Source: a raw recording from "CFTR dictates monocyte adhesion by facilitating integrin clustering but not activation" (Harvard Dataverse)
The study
The authors ask how CFTR, the channel mutated in cystic fibrosis, affects monocyte adhesion and the integrins involved. In this assay, monocytes are filmed in a flow chamber, which the paper describes as coated with P-selectin and ICAM-1. Cell source is not recorded here; other folders use human blood monocytes.

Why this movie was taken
It is one field of many, recorded on three days with or without the chemokine CCL2 and with 0, 10 or 50 µM CFTR inhibitor. This one has 50 µM inhibitor (compound and timing not recorded) and no CCL2 (inferred from the folder label). 'Adherence' names the assay, not each cell's behaviour. The single greyscale panel is transmitted light with DIC-like relief; nothing is fluorescently labelled, so integrins cannot be seen. Dark bands at top or bottom appear to be channel walls. There are 30 raw frames, 0.1 s apart (inferred), 0 to 2.9 s, 512 x 512 px at about 0.97 µm per pixel (inferred), with fixed contrast and no registration or shading correction. Shear stress and time since perfusion began are unknown; cell density differs between fields.

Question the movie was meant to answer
How do monocytes treated with CFTR inhibitor, without CCL2, behave on the coated surface during this short recording?

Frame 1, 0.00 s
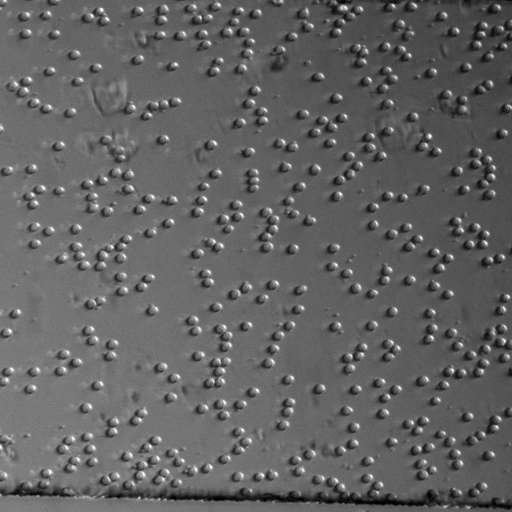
Monocytes lie on a flow-chamber floor coated with P-selectin and ICAM-1, a stripped-down stand-in for inflamed endothelium. In other work, PSGL-1 on the monocyte forms brief, force-bearing bonds with P-selectin that let the cell tether and roll. Chemokine signals such as CCL2 then switch integrins (LFA-1, Mac-1) to high-affinity forms that grip ICAM-1, so the cell arrests, spreads and crawls. CFTR conducts chloride and bicarbonate, and the study asks whether it helps control that integrin step. Here CFTR is inhibited and no CCL2 is added, so firm attachment would suggest that integrins engaged without this chemokine, though selectin bonds or weak flow could also hold cells.

At this moment several hundred monocytes occupy the surface, nearly all in one focal plane, so they have settled on or very near the coating. They are compact and round, roughly 10–12 µm across, with no broad lamellipodia, so few if any have spread; a few carry small bumps that could be protrusions or attached debris. Many sit in pairs and short curved chains, possibly because captured cells snag others, or simply through crowding as they settled. A single frame cannot separate rolling, arrested and merely resting cells; their displacement over the coming seconds will.

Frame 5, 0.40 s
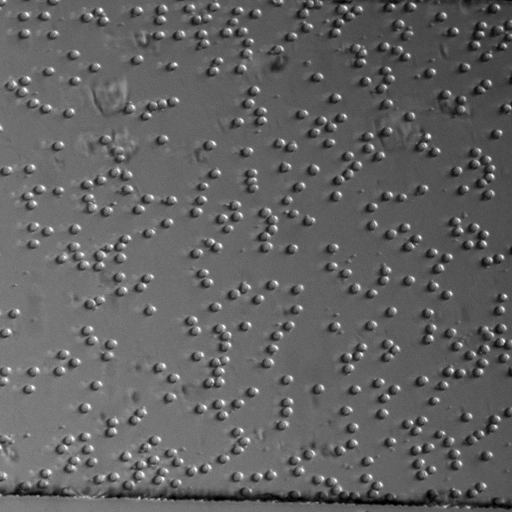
The monocytes are creeping downstream at uneven speeds, as expected if shear pulls on cells held by short-lived bonds. Most have moved about 1 µm or less in 0.4 s, while a minority have advanced roughly 2–5 µm, all in the same direction along the channel wall. The wall and the marks on the floor stay put, so the cells themselves are moving. At up to about 13 µm/s, the fastest greatly exceed typical monocyte crawling, and they stay round, so flow rather than motility probably drives them.

Within one close pair, a cell slides about 3 µm while its partner barely moves. Such cells are not rigidly joined, and each probably carries its own changing set of bonds. P-selectin–PSGL-1 rolling fits this best, though slow tumbling in weak flow is possible. The near-stationary cells may be held by integrin–ICAM-1 bonds, but 0.4 s is too short to distinguish arrest from a pause.

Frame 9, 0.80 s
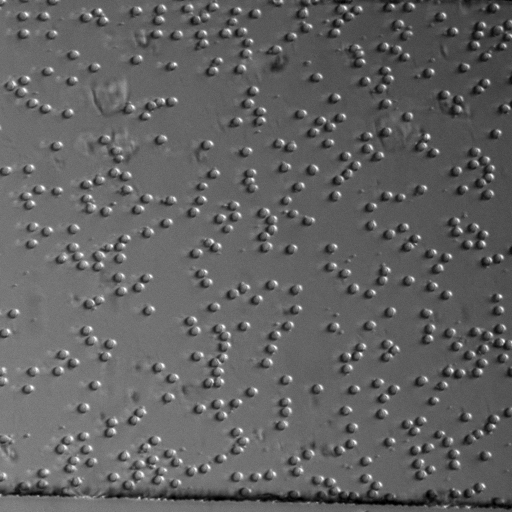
The monocytes keep creeping downstream in a graded spread of speeds, which fits a population held by bonds of differing number or lifetime. Most advance about 1 µm or less over these 0.4 s, a minority slip 2–4 µm, and some show almost no displacement.

Beside the channel wall, one cell breaks free and is caught again. Already slipping, it leaves a neighbour that hardly moves, covers about 19 µm in 0.2 s (near 100 µm/s) while its motion smears its image, and is down to less than 1 µm per 0.1 s by 0.80 s. Probably its last P-selectin–PSGL-1 bonds failed and new ones caught it. The burst shows that flow here can carry a poorly held cell about fifty times faster than the typical creep of 2 µm/s, so weak flow alone cannot explain the slow majority.

Another monocyte slides out of a cluster at a nearly even 20 µm/s, covering 8 µm while its nearest neighbour moves about 1 µm. Cells side by side should feel similar shear, so such differences point to local adhesion, although height above the floor could also contribute.

No cell visibly spreads or flattens. The near-stationary ones could be integrin-held, but slow selectin rolling would look the same over so short a time, so no effect of CFTR inhibition can be inferred from them.

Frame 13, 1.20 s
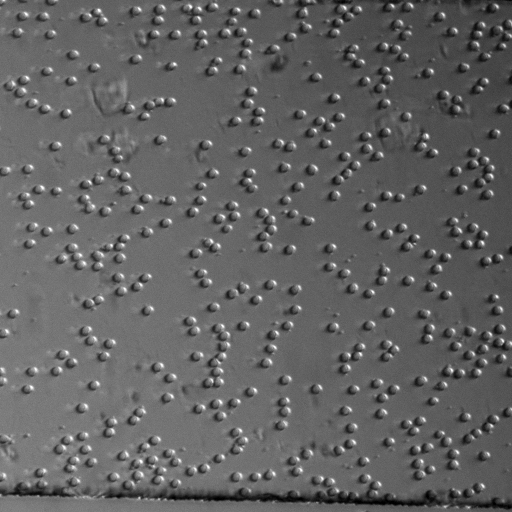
The monocytes roll or slip unevenly, as expected if a few bonds hold, break and re-form under shear, though most do so without clear jumps. The typical cell again creeps 1 µm or less, its speed varying by more than half its mean from one 0.1 s step to the next; only a handful slip more than 1.5 µm in a single step.

In a tight cluster toward the far wall, one cell slides about 8 µm past a neighbour that shifts 1.5 µm. It speeds up to nearly 40 µm/s and then slows over several steps, so its bonds probably weaken and recover progressively rather than all at once. A more isolated monocyte slips 5 µm in the first 0.2 s and then slows sharply, and another pauses before a single 2.5 µm jump.

In other work, neutrophils and HL60 cells rolling on P-selectin, with or without ICAM-1, also alternate motion with brief stops (PMC10164934). Simple drag on unbound cells would give steadier movement, so this modestly strengthens the rolling interpretation, although uneven coating or cell contacts could also cause jerks.

The cells stay round, and even the slowest show no spreading. Their integrin state, and any effect of CFTR inhibition, remains unresolved.

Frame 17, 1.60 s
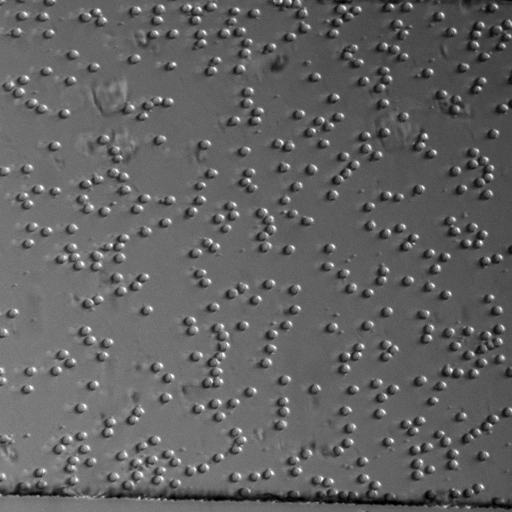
The monocytes are still rolling or slipping at different speeds, and no wider arrest is developing. Most creep downstream by about 1 µm or less, while a minority advance 3–5 µm, so the typical cell still seems to be restrained by bonds that turn over.

The quicker cells move in two ways. One isolated monocyte creeps about 1 µm in 0.2 s and then advances 3 µm in the next 0.2 s, as if its P-selectin–PSGL-1 bonds were giving way. Another covers between 4 and 5 µm at a nearly even 11 µm/s, while the cell beside it moves less than 1 µm. Steady gliding could come from many small bond exchanges or from loose contact with the floor, so the stop-and-go argument does not cover every cell.

At the upstream side of a crowded cluster, a cell suddenly slides in and one ends up wedged among its neighbours, with a motion-smeared image at 1.50 s. Either a single cell shot roughly 17 µm past a nearly still neighbour, or two cells moved about 8–10 µm each in a collision; their overlap leaves this open. In both readings the crowd probably helped to stop the motion, so new bonds need not have done so alone.

The cells remain round, so integrin engagement and any effect of CFTR inhibition are still unresolved.

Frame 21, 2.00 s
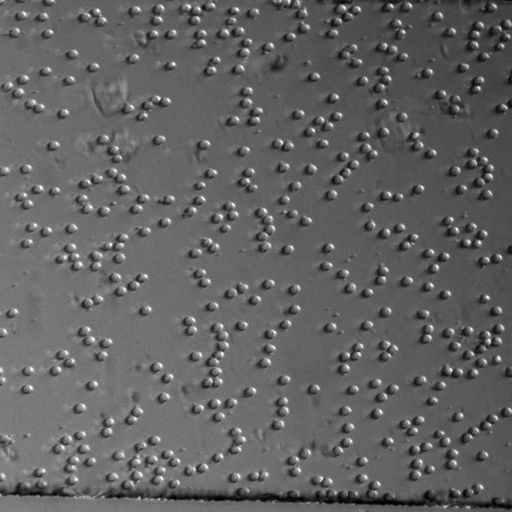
The coating is still holding back most monocytes, while one cell goes through an abrupt release and what looks like recapture. This cell, in a close pair, moves less than 2 µm in 0.2 s, slides between 5 and 6 µm in the next 0.1 s, and then slows to about 1 µm per 0.1 s, while its partner advances only about 2 µm over the whole interval. Probably its last load-bearing P-selectin–PSGL-1 bond broke and new ones caught it, though contact with the partner could have helped to brake it.

The burst, near 55 µm/s, again shows that flow can push a poorly held cell far faster than the typical creep of about 2 µm/s, so the slow majority are being restrained.

Another monocyte glides about 4 µm at a fairly even 11 µm/s, so rolling need not be jerky. The cells remain round, leaving integrin grip and any effect of CFTR inhibition unresolved.

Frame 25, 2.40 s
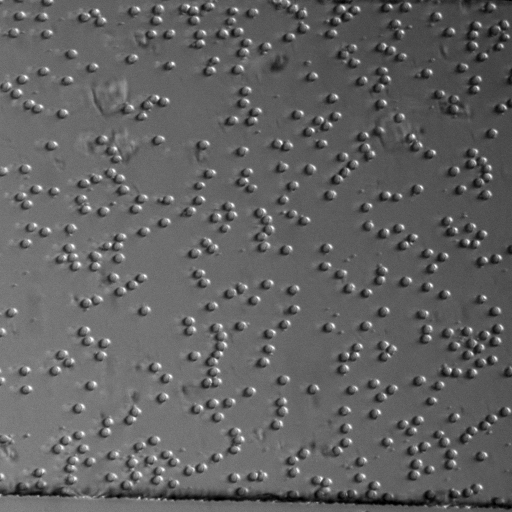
The coating is still restraining most monocytes, and bonds keep failing one cell at a time rather than across the population. The typical cell again creeps about 1 µm or less downstream, a few do not measurably move, and a minority advance 3–7 µm.

The largest release comes from the crowded upstream cluster. A cell wedged between two neighbours shifts only 1–2 µm in 0.2 s, then moves about 11 µm in 0.1 s (near 110 µm/s), blurred in the first frame after the jump, and stops sharply beside a cell farther downstream while its former neighbours stay in place. Probably its few bonds gave way, and new bonds, contact with the next cell, or both caught it.

Two cells beside the same floor mark show different dynamics. One moves less than 1 µm in 0.3 s, then slips 3–4 µm in the last 0.1 s, probably because a load-bearing P-selectin–PSGL-1 bond broke; the interval ends before any recapture could be seen. The other drifts 3–4 µm, mostly early, and then slows almost to a stop while its partner moves only about 1 µm, as if new bonds were braking it. The mark could mean locally altered coating, but that is a guess.

No cell spreads or flattens, so integrin engagement and any effect of CFTR inhibition remain unresolved.

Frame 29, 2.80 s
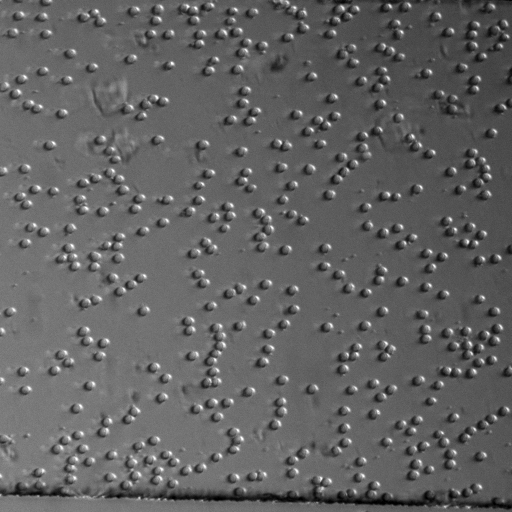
The coating continues to restrain most monocytes without stopping them: the typical cell creeps another 1 µm or less downstream, while a minority advance 3–6 µm. One isolated cell moves about 1 µm in 0.2 s and then slips more than 2 µm, probably as bonds failed, while another covers a similar distance almost evenly.

One monocyte in a close pair drifts about 4 µm at a fairly even 10 µm/s, while its partner moves about 2 µm. At the last moment its relief suddenly weakens and blurs. It may be lifting off the floor after losing its remaining P-selectin–PSGL-1 bonds, but a free cell passing overhead could look the same, and one frame cannot settle this.

Some cells really do roll: since 0.00 s, a bump on one monocyte has swung from its upstream to its downstream side while the cell moved only about 6 µm. Monocytes with inhibited CFTR and no CCL2 thus mostly creep as slow rollers, with no visible spreading. Selectin bonds probably carry this, but integrins may help to brake it: in other work on neutrophils, P-selectin alone activates nearby β2 integrins within a second (PMC9692129), and adding ICAM-1 slows rolling (PMC10164934). Whether inhibition weakened integrin grip requires untreated cells at matched shear and longer tracking.

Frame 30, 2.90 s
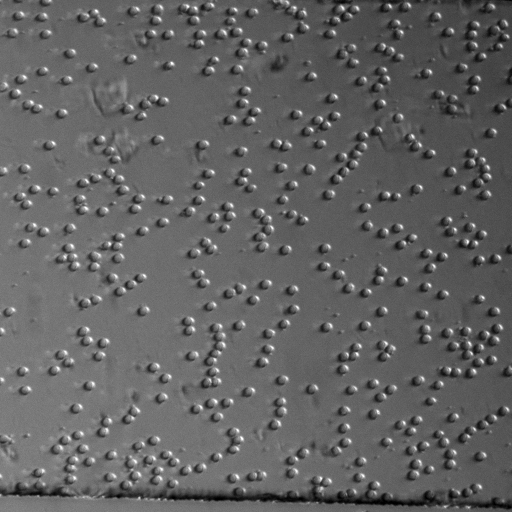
One monocyte has probably lost its restraining bonds: the cell that blurred at 2.80 s now appears about 10 µm downstream, between two neighbours in a diagonal chain, while its former partner moves only about 1 µm. That is close to 100 µm/s, roughly ten times its earlier drift, and fits failure of its last P-selectin–PSGL-1 bonds followed by nearly free transport along the floor. Its relief has partly sharpened, so it stayed close to the surface, and the earlier blur may have been fast motion rather than lift-off. Whether new bonds or the chain caught it cannot be known, because the movie ends here.

Nearly all the others shift by less than about 0.5 µm, and none of them by much more than 1 µm. This contrast strengthens the view that adhesion holds back the slow majority. None spreads, so integrin grip and the effect of CFTR inhibition remain unresolved.

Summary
Monocytes under shear are moved downstream while bonds to the coating probably hold them back. In other work, PSGL-1 bonds to P-selectin form and break quickly, allowing rolling, whereas activated, clustered integrins gripping ICAM-1 stop cells. From 0.00 to 2.90 s, several hundred round monocytes crept the same way while the channel wall stayed fixed. The typical cell moved 4–8 µm (median 6 µm), or about 2 µm/s. On at least one, a bump swung from the upstream to the downstream side, showing true rotation. Many pairs, chains and rings largely persisted.

A minority slipped or glided faster. One cell left a crowded cluster, moving about 15 µm by 0.80 s, then about 6 µm over the next 0.8 s and 1–2 µm over the next, as if bonds recaptured it. Brief bursts of about 50–110 µm/s hit single cells beside the channel wall (0.4–0.6 s), in a pair (1.8–1.9 s), in the upstream cluster (2.2–2.3 s) and in another pair (2.8–2.9 s); the first three slowed again within 0.1–0.3 s. So flow was strong enough to carry a released cell, and adhesion held the rest. No cell visibly spread, and no wave of arrest or detachment occurred.

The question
The movie answers partly. With CFTR inhibitor and no CCL2, most monocytes stay near the coated surface and roll slowly. Lasting arrest is rare: only about 1% of some 370 tracked objects moved less than 1 µm between 0.00 and 2.90 s, and half of the cells that moved least in the first 0.4 s went on to travel 3 µm or more in all. Frames 0.50–0.80 and 2.20–2.40 s show release and slowing best.

It cannot show by itself whether inhibition changed this behaviour. Two same-day fields without inhibitor or CCL2 look similar: cells mostly creep, with medians of about 6 and 11 µm and 1–9% staying put. In one field with inhibitor plus CCL2, about 86% stayed put, so arrest is recognisable in this assay. Few fields, differing cell density and unknown shear prevent a firm comparison. Other work reports that CFTR-deficient monocytes fail at integrin clustering rather than activation, in chemokine-induced adhesion (PMC13685610); without CCL2 that step would barely be tested. Integrins are unlabelled, and three seconds is too short to judge spreading or durable adhesion.

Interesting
1. Neighbours differ in speed: in two close pairs, one cell moved about 12 µm over the movie and its partner about 6 µm. Across all close pairs, partners' speeds were essentially uncorrelated, so adhesion seems to be set cell by cell. PSGL-1 number, microvilli or very local coating may differ. The difference is clear, its cause is not. Label PSGL-1 while tracking, and test uniform coatings and P-selectin blockade.

2. Fast motion can be sustained as well as jerky. One isolated cell moved about 7–8 µm in each 0.8 s interval until 2.40 s, then only about 2 µm in the last 0.5 s. It may hold many short-lived bonds, then gain stronger ones, perhaps including integrins that P-selectin itself can activate (PMC9692129, neutrophils). The track is fairly certain, the mechanism speculative. Film faster at known shear, with selectin- or ICAM-1-only coatings and integrin-activation reporters.

3. Monocytes sit in curved chains and rings that persist while creeping. Captured cells may recruit others, though chance settling is possible; crowded cells crept no slower than isolated ones, so contact does not seem to slow them. I am unsure, because their formation was not filmed. Film from the start of perfusion, compare spacing with random placement, vary density and block PSGL-1 or L-selectin.

